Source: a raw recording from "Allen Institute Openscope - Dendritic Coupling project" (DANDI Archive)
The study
Awake head-fixed mice, free to run on a wheel, watch Gabor-patch sequences and natural movies whose learned patterns are violated in later sessions. Two depths of visual cortex are imaged at once to ask whether coupling between apical dendrites and cell bodies depends on how well visual input matches predictions.

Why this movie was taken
It is one of many recordings in the collection, not chosen for its content, and has no violations. Female, 88 days old, Rbp4-Cre;Camk2a-tTA;Ai93; anteromedial visual area. Layer 5 pyramidal neurons express GCaMP6f (grey, brighter when calcium rises). Left: nominal depth 13 µm, aimed at apical dendrites. Right: 339 µm, aimed at cell bodies. A bright cell can ghost at the same spot in the other panel. Two-photon, 9.5 Hz, three raw frames averaged per movie frame (about 0.32 s), 160 frames, 0 to 50.18 s, an excerpt of a longer recording. Blank screen 0 to 9.8 s, then Gabor sequences ('rotate' block; four 0.3 s images and 0.3 s blank, every 1.5 s), so single images are barely resolved. Mean running speed was 1 to 3 cm/s from 5 to 17.5 s, otherwise 0. Motion-corrected and denoised by the authors; contrast fixed separately per panel, gamma 0.7. Scale not recorded; orientation may be rotated or mirrored.

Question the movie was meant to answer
Does calcium activity in each plane change over time, with the stimulus or with running, and do the two planes change together?

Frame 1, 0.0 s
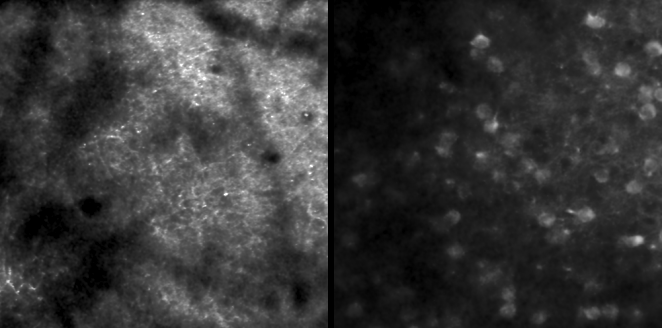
Layer 5 pyramidal neurons in the anteromedial visual area span the cortical depth: each cell body sends an apical dendrite toward the pia, where it branches into a tuft. From other work, feedback and thalamic axons contact the tuft heavily, while other inputs reach the basal and perisomatic dendrites. Back-propagating spikes and dendritic calcium spikes can link the two compartments, and the experiment asks how tightly they are linked when vision matches or violates prediction. GCaMP6f reports calcium entering during spikes or local dendritic events, and its signal outlasts them by hundreds of milliseconds.

Now the screen is blank and the mouse is still. In the superficial plane, thin tuft processes form a dense mesh with scattered bright points, probably dendrites in cross-section or spines, interrupted by dark shadows that are probably blood vessels. A branched process at one edge stands out. In the deep plane, many cell bodies appear as rings around darker nuclei, as expected for a largely cytosolic indicator, and a few show a proximal dendrite stub. Most are dim and a few are bright, consistent with sparse spontaneous firing, but expression differences could look the same in one frame. No tuft can be traced to its soma here.

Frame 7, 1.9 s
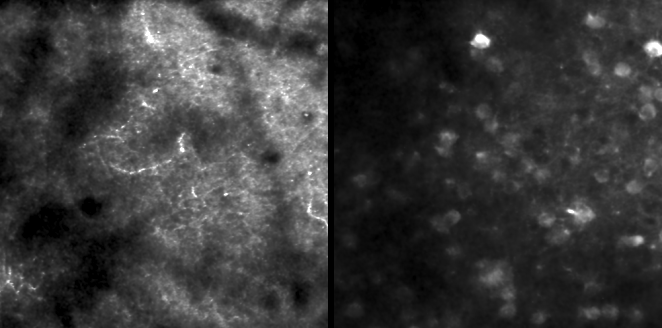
Spontaneous activity now appears in both compartments while the screen is blank and the mouse is still, so neither stimulus nor running explains it. In the superficial plane, several tuft branches that were barely visible fill with calcium together by 1.9 s, including a long curved, beaded process and short segments nearby. A branch at the tissue edge starts one frame earlier. Calcium rising along whole stretches rather than at single points suggests a regenerative event, such as a dendritic calcium spike or a back-propagating burst. Some segments may belong to one neuron's tuft.

Among the cell bodies, one brightens from about 0.6 s and climbs further by 1.9 s, another rises steeply from 1.6 s, and a few others follow more weakly, while a cell with a dendrite stub dims early. Most barely change. The planes overlap in time, but no branch is traced to a soma. The uppermost bright process overlies the brightest soma, yet it stayed dim while that soma was already bright at 0.6 to 1.6 s and jumped only at 1.9 s, so it is a real dendrite rather than mainly a ghost.

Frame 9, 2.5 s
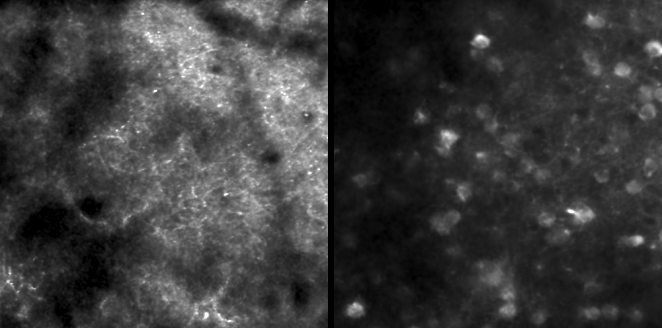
The first set of dendrites recovers as a different set of neurons becomes active, still with a blank screen and no running. The curved, beaded tuft process and the short segments near it lose most of their calcium by 2.5 s, and the edge branch has already faded at 2.2 s, as expected after a brief event once calcium is pumped out. By 2.5 s the uppermost process has lost about 60% of its jump and the soma beneath it about 40%. Thin dendrites probably clear calcium faster than large cell bodies, so this modest mismatch does not show uncoupling.

Meanwhile a new branched tuft region lights up from 2.2 s and strengthens by 2.5 s, and a fainter process appears beside a probable vessel. Among the somata, one begins at 2.2 s and climbs steeply; at least three others brighten mainly by 2.5 s. Both planes therefore gain activity together, perhaps through shared spontaneous input, but this does not establish that these branches and somata belong to the same neurons.

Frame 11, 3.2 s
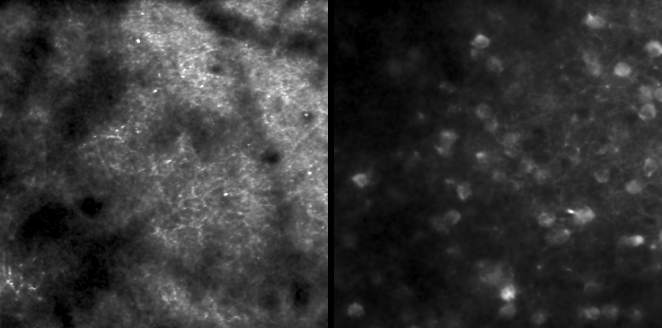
The earlier burst is winding down in both compartments, but other somata keep joining while the screen is blank and the mouse is still. In the superficial plane, the branched tuft region that peaked at 2.5 s has lost most of its calcium by 2.8 s and is back in the mesh by 3.2 s, as is the process beside the probable vessel. The separate branched process at the tissue edge stays bright, so its signal is not part of that brief event.

Among the cell bodies, one jumps at 2.8 s, along with a thin process next to it that is probably its proximal dendrite, then begins to dim. Another rises only by 3.2 s. Several previously active somata fade at different rates, suggesting staggered spike bursts. No comparably extended new tuft event accompanies the late somata. Weak back-propagation into the tuft could explain this, but so could branches outside the imaged plane or field, so it does not demonstrate uncoupling.

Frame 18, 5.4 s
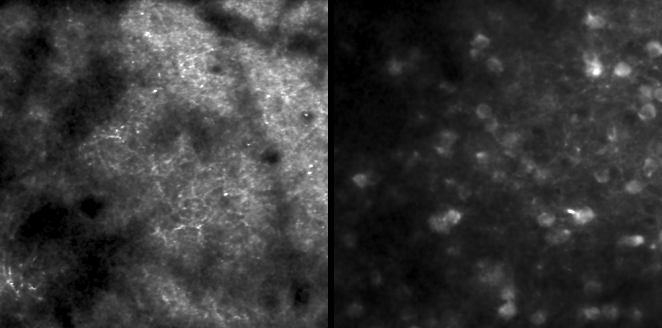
Spontaneous activity continues as staggered events in different neurons, and new somata become active just as slow running begins near 5 s. The soma at the tissue's far edge flares at 3.5 s and has mostly recovered by 4.4 s, consistent with one short spike burst. In the tuft plane, a short branched dendrite brightens from 3.8 s, peaks around 4.7 s and is still visible at 5.4 s. This slower course than the earlier tuft events suggests repeated or sustained calcium entry. No similarly bright soma lies at the matching spot, so ghosting is unlikely.

Two neighbouring somata begin rising by 5.0 s and climb clearly by 5.4 s, when another soma jumps sharply. Running-related arousal or motor input could have recruited them, but a single onset amid ongoing spontaneous firing cannot show that. The tuft branch is already fading as they rise, and no broad tuft activation joins them yet; untraced or out-of-plane branches leave coupling unresolved.

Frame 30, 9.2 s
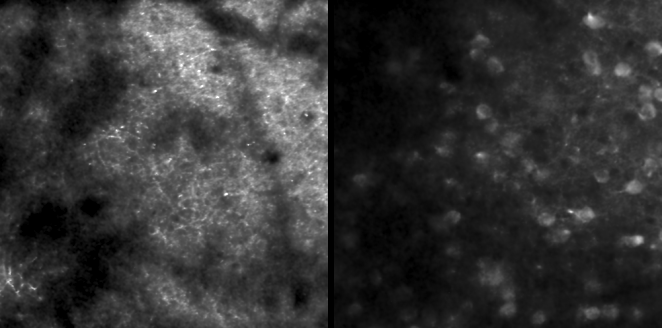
Activity thins out in both compartments although slow running continues under the blank screen, so running does not produce a sustained, population-wide calcium rise here. The soma that jumped at 5.4 s peaks at 5.7 s, together with a diffuse cell far from it, while the two neighbouring somata lose most of their signal by 6.0 s; all have largely faded by 6.6 s. Around 7.3 s few somata are changing. Isolated bursts follow: an edge soma flares at 7.9 s, and at 8.5 s one ring-shaped soma jumps while a distant soma brightens less. Both have largely recovered by 9.2 s, consistent with short spike bursts.

The short tuft branch, which had been fading, brightens a second time at 6.0 s, peaks at 6.3 s and has sunk back into the mesh by about 7 s, so calcium entered it at least twice. No extended tuft event accompanies the 8.5 s somatic bursts. Those spikes may have propagated weakly into the tuft, but their branches could equally lie outside the imaged plane.

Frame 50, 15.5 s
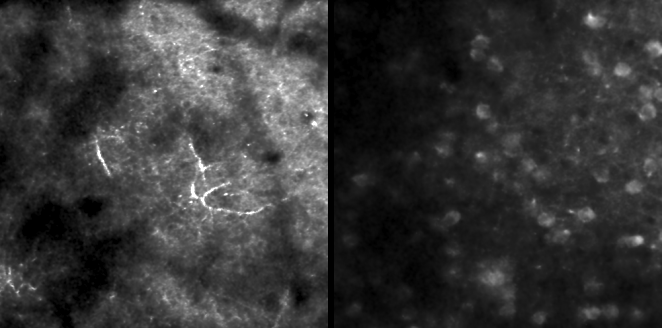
A joint somatic and tuft burst begins just before the Gabor sequences, during slow running, so the screen change probably did not trigger it. Two widely separated cell bodies, one with its dendrite stub, rise sharply at 9.5 s and peak at 9.8 s, the nominal Gabor onset. Spots at their matching positions in the superficial plane are ghosts, but thin tuft branches at the tissue edge and beside a probable vessel light up in the same frames and are real dendrites. Shared internal or running-related input could explain this. A third soma, the one that flared at 5.7 s, peaks at 11.4 s, and all have mostly recovered by 12.3 s.

A tuft patch and the edge branch then brighten at 14.5 s, and the ring-shaped soma fires again at 14.8 s. A long forked dendrite and a separate straight branch, faint at 15.1 s, light up along their lengths at 15.5 s, suggesting regenerative calcium entry, perhaps within one tuft. Only modest somatic brightening accompanies them. In primary visual cortex only about 1% of layer 5 tuft events lacked a somatic one (PMC6974354), so the parent soma more likely lies out of view than silent.

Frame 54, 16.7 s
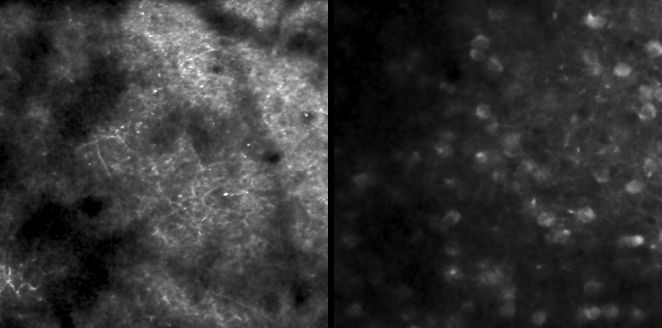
The tuft event ends quickly, and the forked dendrite and the separate straight branch clear their calcium together. Both have dimmed by 15.8 s, are mostly back in the mesh by 16.1 s and leave only faint outlines at 16.7 s. This parallel decay fits one brief regenerative event shared within a tuft, but two neurons activated together would look similar. The small bright points between the fork's arms persist, so they probably belong to other processes. The edge branch also stays bright.

Among the deep cells, the diffuse one remains bright at 15.8 s and then fades through 16.7 s, lagging the dendrites. Slower clearance in a larger compartment could explain this lag, so it neither identifies the cell as the parent nor shows uncoupling. A small soma near it brightens only at 16.7 s, without a comparable new tuft event.

A new Gabor sequence should start near 15.8 s, yet these branches do not reignite, so they do not respond to every sequence.

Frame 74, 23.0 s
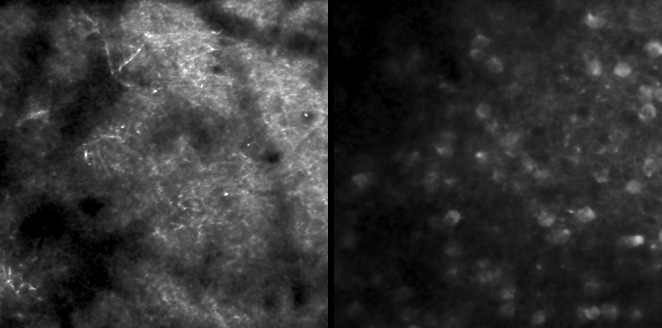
Tuft and somatic events continue at a similar sparse level after running stops at about 17.5 s, so neither compartment needs locomotion to become active. A thin, straight tuft dendrite and a short upright neighbour fill with calcium from 18.3 s, peak at 18.6 s and are already fading at 18.9 s, when an edge soma flares near the opposite border. The dendrite therefore leads, which argues against that soma's spikes having driven it. At 20.2 s the soma that fired at 5.7 and 11.4 s flares again. Thicker branches near the first dendrite's border fill from 20.5 s, peak at 20.8 s as the ring-shaped soma brightens, and fade by 22.1 s; a distant soma peaks at 21.8 s.

At 23.0 s a V-shaped pair of dendrites and shorter segments farther away light up beside the dark shadows, without a comparable somatic surge. Calcium spread along whole branches again suggests regenerative events, possibly in one neuron for the V. In primary visual cortex tuft events without a somatic one are rare (PMC6974354), so an unseen parent cell is likelier than purely local spiking.

Some cells recur over these Gabor sequences, but no shared response is locked to each one.

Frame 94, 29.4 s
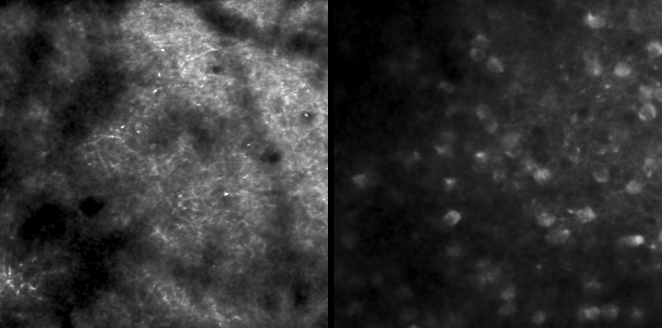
Somatic and tuft calcium rise together once, then cell bodies fire in turn with little tuft activity, all while the mouse is still and the Gabor sequences repeat. A short thick tuft segment beside a probable vessel and pieces of a long thin dendrite fill with calcium from 23.7 s, the same frame in which an edge soma flares with a thin process, probably its dendrite; by then the V-shaped dendrites have cleared. A back-propagating burst could link these compartments, but no branch is traced to that soma, and independent neurons could coincide. Both tuft signals are nearly gone by 24.6 s.

The soma that flared at 20.2 s flares again at 25.2 s, a distant edge soma peaks at 25.9 s, and a third at 26.8 s, when only two short tuft segments brighten. After a lull, a small soma and the third cell fire at 28.7 s and another soma at 29.0 s; all are fading by 29.4 s. Weak back-propagation or out-of-plane tufts could explain the missing tuft events. Several cells have now fired more than once, yet at different points in the 1.5 s sequence, so there is still no shared stimulus-locked response.

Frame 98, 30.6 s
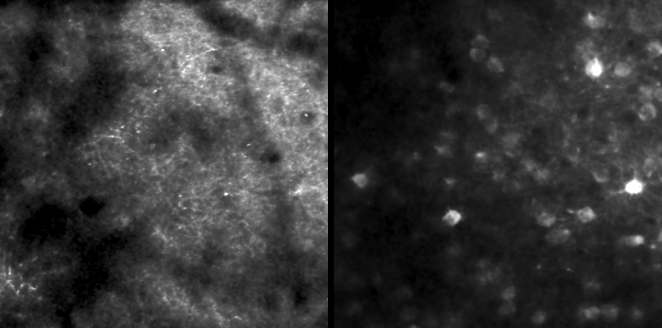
Layer 5 cell bodies fire in quick succession while the tufts show no comparable event, with the mouse still and a Gabor sequence playing. The soma with a dendrite stub fills with calcium at 29.7 s, peaks by 30.0 s and has nearly recovered by 30.6 s, consistent with a short spike burst. A distant soma follows at 30.3 s and stays bright. At 30.6 s two more somata surge and a third, far from them, brightens more modestly. One of the surging cells had risen slightly at 30.3 s, and its fine radiating processes now light up too, so calcium or spikes probably reach its proximal dendrites.

A faint patch in the superficial plane at that cell's matching spot is probably a ghost, so it is not evidence of tuft coupling. Weak back-propagation or out-of-plane tufts remain possible. The cells start at different phases of one sequence, which could reflect different image preferences or ongoing activity; one sequence cannot separate these.

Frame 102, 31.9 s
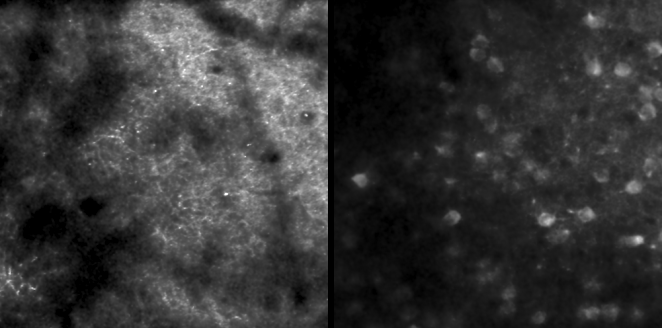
The somatic bursts end one by one and the activity passes to other neurons, still without an extended tuft event in the superficial plane. The two somata that surged at 30.6 s lose most of their extra calcium by 31.2 s. In the one with radiating processes, these fine dendrites largely fade by then while the soma stays elevated, which supports faster calcium clearance from thin dendrites.

An isolated soma far from the others peaks at 30.9 s. A soma beside the stub-bearing cell then jumps at 31.2 s, along with a thin process that is probably its proximal dendrite. It stays bright at 31.6 s and has mostly recovered by 31.9 s, consistent with another short spike burst. The faint superficial patch matching the isolated soma is probably its ghost.

A new sequence should begin near 30.8 s, so these two cells could be responding to its early images, but one presentation cannot separate this from ongoing firing. The persistent edge branch shows no matching change.

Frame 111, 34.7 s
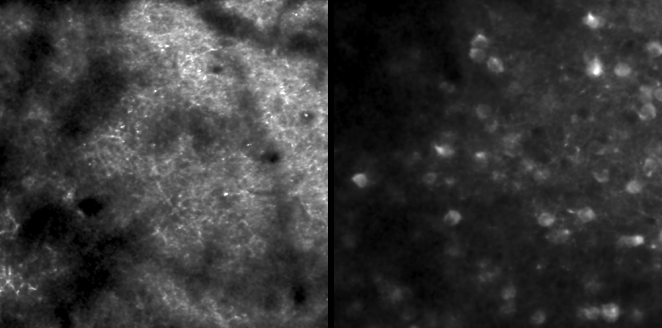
Layer 5 cell bodies fire in another relay, and thin tuft branches join late in it, with the mouse still and the Gabor sequences repeating. By 32.8 s the isolated edge soma fills with calcium, while a distant soma near another border brightens more modestly. A third soma rises at 33.5 s and peaks at 33.8 s. Its neighbour, which fired at 30.6 s, jumps at 33.8 s, peaks at 34.1 s and has lost about half of the extra calcium by 34.7 s, consistent with a short spike burst. As it fades, the distant border soma fires again at 34.4 s, and another soma brightens at 34.7 s.

In the superficial plane, fine branches on either side of a dark shadow, probably a vessel, light up sharply at 34.4 s and are already half faded at 34.7 s. No bright soma lies at either matching spot, so ghosting is unlikely. Their peak coincides with the border soma's second burst and with a smaller rise in one cell of a touching group, so either could share their tuft, but none is traced. The largest somatic burst had no comparable tuft event in view.

A sequence should start near 33.8 s, yet cells begin before, at and after that time, again without a shared locked response.

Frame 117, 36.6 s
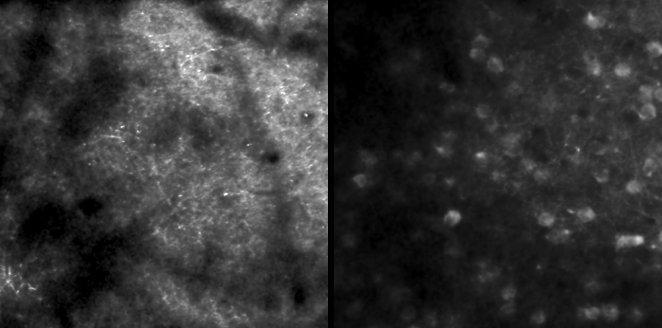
The previous somatic bursts end, and calcium then rises in a small process and two other cell bodies, with the mouse still and the Gabor sequences repeating. The lower cell of the touching pair peaks at 35.0 s, as does a soma some distance away, and both have lost most of their extra calcium by 35.3 s, consistent with short spike bursts. The soma that surged at 33.8 s declines more slowly.

In the deep plane, a compact point among thin processes jumps at 36.0 s, stays bright at 36.3 s and dims by 36.6 s. It is much smaller than a soma, so it is probably a dendritic branch point or the apical trunk of a deeper neuron crossing the plane. Two separated somata brighten from 36.3 s.

The tuft branches beside the probable vessel have faded by 35.3 s, again a brief event. A short tuft process elsewhere brightens only modestly, with no identifiable somatic partner. A sequence should start near 35.3 s, but these staggered onsets show no shared locked response.

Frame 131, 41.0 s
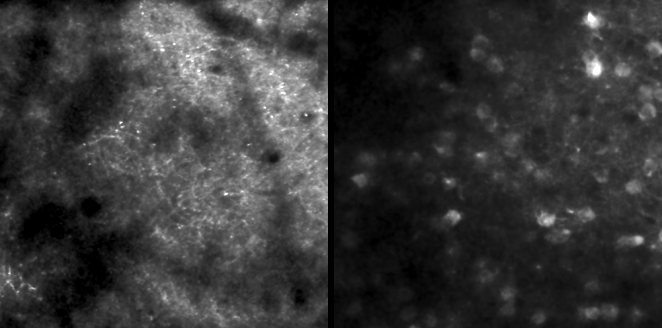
Layer 5 cell bodies go quiet and then fire in another relay, while the mouse is still, the Gabor sequences repeat and no extended tuft event appears. The two somata that were rising at 36.6 s lose most of their extra calcium by 37.2 s, and few cells change until 38.8 s. At 39.1 s a soma beside a dimmer ring-shaped neighbour and a distant soma jump together, and the small process active at 36.0 s follows at 39.4 s. Its return supports a dendrite or a deeper neuron's trunk that fires repeatedly.

All three have largely recovered by 40.4 s, when another soma flares strongly; the superficial spot at its matching position is probably a ghost. At 41.0 s the first soma surges again and two others brighten moderately.

Sequences should begin near 38.3 and 39.8 s, so the first soma fires about 0.8 s into one and 1.2 s into the next, during the third image and then around the closing blank. It also fired at 25.2, 30.6 and 33.8 s, at still other phases. This repeated bursting therefore looks like the cell's own ongoing activity rather than a preference for one image.

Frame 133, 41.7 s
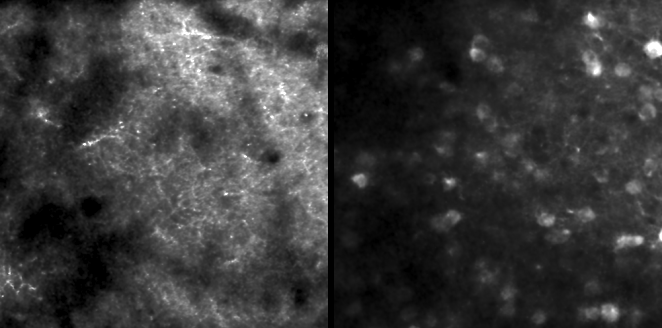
Tuft and somatic calcium now rise within the same frame, the broadest joint activation since the Gabor sequences began. Little changes in the tufts at 41.3 s; by 41.7 s a long branched dendrite beside a probable vessel, a beaded process across the field and several shorter segments fill with calcium. No bright soma lies beneath the main branches, so these are probably real dendritic events, and their spread along branches suggests regenerative entry, likely in several neurons.

Among the cell bodies, an edge soma surges, and the lower cell of a touching pair and several scattered somata brighten, while the soma that surged at 41.0 s fades. The faint superficial patch matching the edge soma is probably its ghost. A second edge soma, the one active at 24.0 s, also fires, and the same thick tuft segment and pieces of the long thin dendrite that lit up with it then light up again. This repeat makes them plausible parts of one neuron, though still untraced.

A sequence should begin near 41.3 s, so its early images could have driven both compartments, but earlier sequences evoked no such response. Shared internal input is equally possible.

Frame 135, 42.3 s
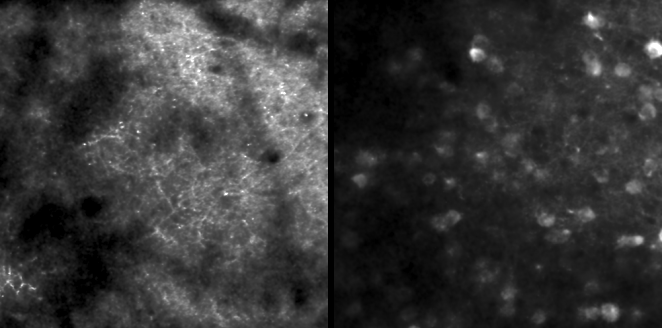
The joint activation is brief: both compartments peak at 42.0 s, and most of the bright tuft dendrites then clear their calcium while the Gabor sequence should still be playing, so the images do not sustain it. The branched dendrite beside the probable vessel and the beaded process brighten further at 42.0 s. By 42.3 s the first has returned to the mesh and the second is a thin outline with scattered points. Their similar decay fits a shared trigger or one neuron's tuft, but does not separate the two.

The cell bodies diverge. The edge soma and the lower cell of the touching pair climb further at 42.0 s and keep over half of their signal at 42.3 s, outlasting the tufts, while an isolated soma near another edge and several others are already fading. A thin process near another soma brightens at 42.0 s and then dims, probably a dendrite. By 42.3 s fine branches in the middle of the tuft plane look somewhat brighter, and a diffuse deep cell rises. The compartments thus rise and peak together, and the somatic outlasting is expected because layer 5 somatic transients are slower than dendritic ones (PMC6974354).

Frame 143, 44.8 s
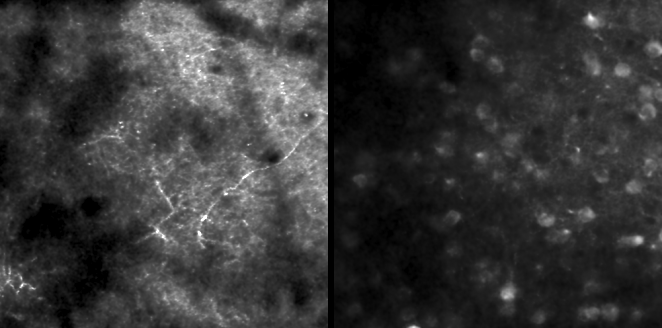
A large tuft event ignites at 44.8 s after somatic and small dendritic events, while the mouse is still and the Gabor sequences repeat. A long dendrite running past a probable vessel and a forked branch nearby fill with calcium along their lengths; both were dim at 44.5 s, so entry is fast and probably regenerative. Their matched time course suggests one tuft. No bright deep structure matches their shapes, which argues against ghosting.

Among the deep cells, the lower cell of the touching pair fades by 43.2 s, as a distant soma surges with a thin process, probably a dendrite, then slowly dims. A compact point with fine branches, probably the one active at 36.0 s, jumps at 43.9 s together with several scattered tuft spots, and the persistent edge branch brightens briefly at 44.2 to 44.5 s. At 44.8 s, in the same frame as the tuft, the distant soma begins a second rise, so a shared neuron or shared input is possible. Another edge soma flares at 44.5 s, one frame too early for its first spikes, which reach tufts within milliseconds, to explain the event.

A sequence should start near 44.3 s, but the one near 42.8 s evoked only a short tuft process by 43.6 s.

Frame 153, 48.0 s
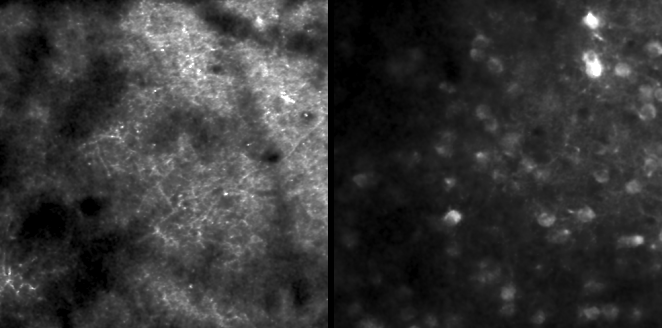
The large tuft event peaks with a strong somatic burst and ends within about a second, while other somata go on firing with the mouse still and the Gabor sequences repeating. The long dendrite and forked branch more than double at 45.1 s, are fading at 45.4 s and are near the mesh by 45.8 s, consistent with a shared regenerative event. The soma with a thin process that surged at 43.2 s flares to its own maximum in that same 45.1 s frame and dims more slowly. Both began at 44.8 s, so they are good candidates for one neuron, or for shared input. That soma's two smaller bursts, at 2.8 and 43.2 s, lit neither branch, as expected if only its strongest burst engages the tuft; no branch links them.

Cell bodies then fire in turn: a small soma at 46.4 s, an edge soma from 47.3 s, and at 48.0 s the lower of two touching cells plus a distant soma. The superficial spot matching the edge soma is probably a ghost. A separate small tuft patch at 48.0 s matches no bright soma, so it may be real local dendritic calcium.

Sequences should begin near 45.8 and 47.3 s, yet different cells follow each.

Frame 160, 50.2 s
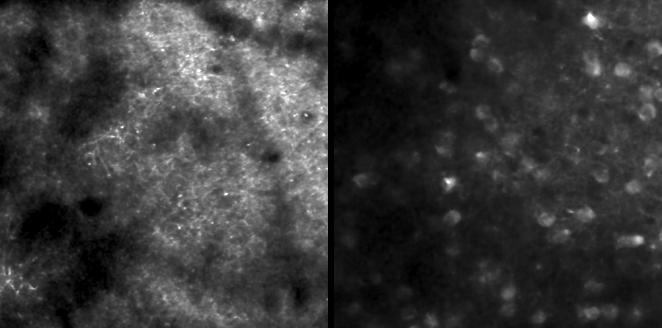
The active neurons recover and the network goes briefly quiet before one small soma fires, with the mouse still and the Gabor sequences repeating. The lower cell of the touching pair dims through 48.3 and 48.6 s and has lost most of its extra calcium by 49.2 s; the distant soma falls faster, mostly by 48.3 s. The small tuft patch remains visible at 48.3 s and fades over the following frames, and thin branches in the middle of the tuft plane sink back into the mesh. This overlap could reflect one neuron or coincidence, since nothing is traced.

The small soma that fired at 46.4 s jumps again at 49.9 s and stays bright at 50.2 s, probably a spike burst. A short curved tuft segment brightens in the same two frames, with scattered points elsewhere, but no long branch lights up. A sequence should start near 48.8 s, so the burst could follow a later image, but the same cell's 46.4 s burst came earlier in its sequence, which does not favour one image.

Across the excerpt, both compartments change over time and sometimes together, without a clear link to stimulus or running.

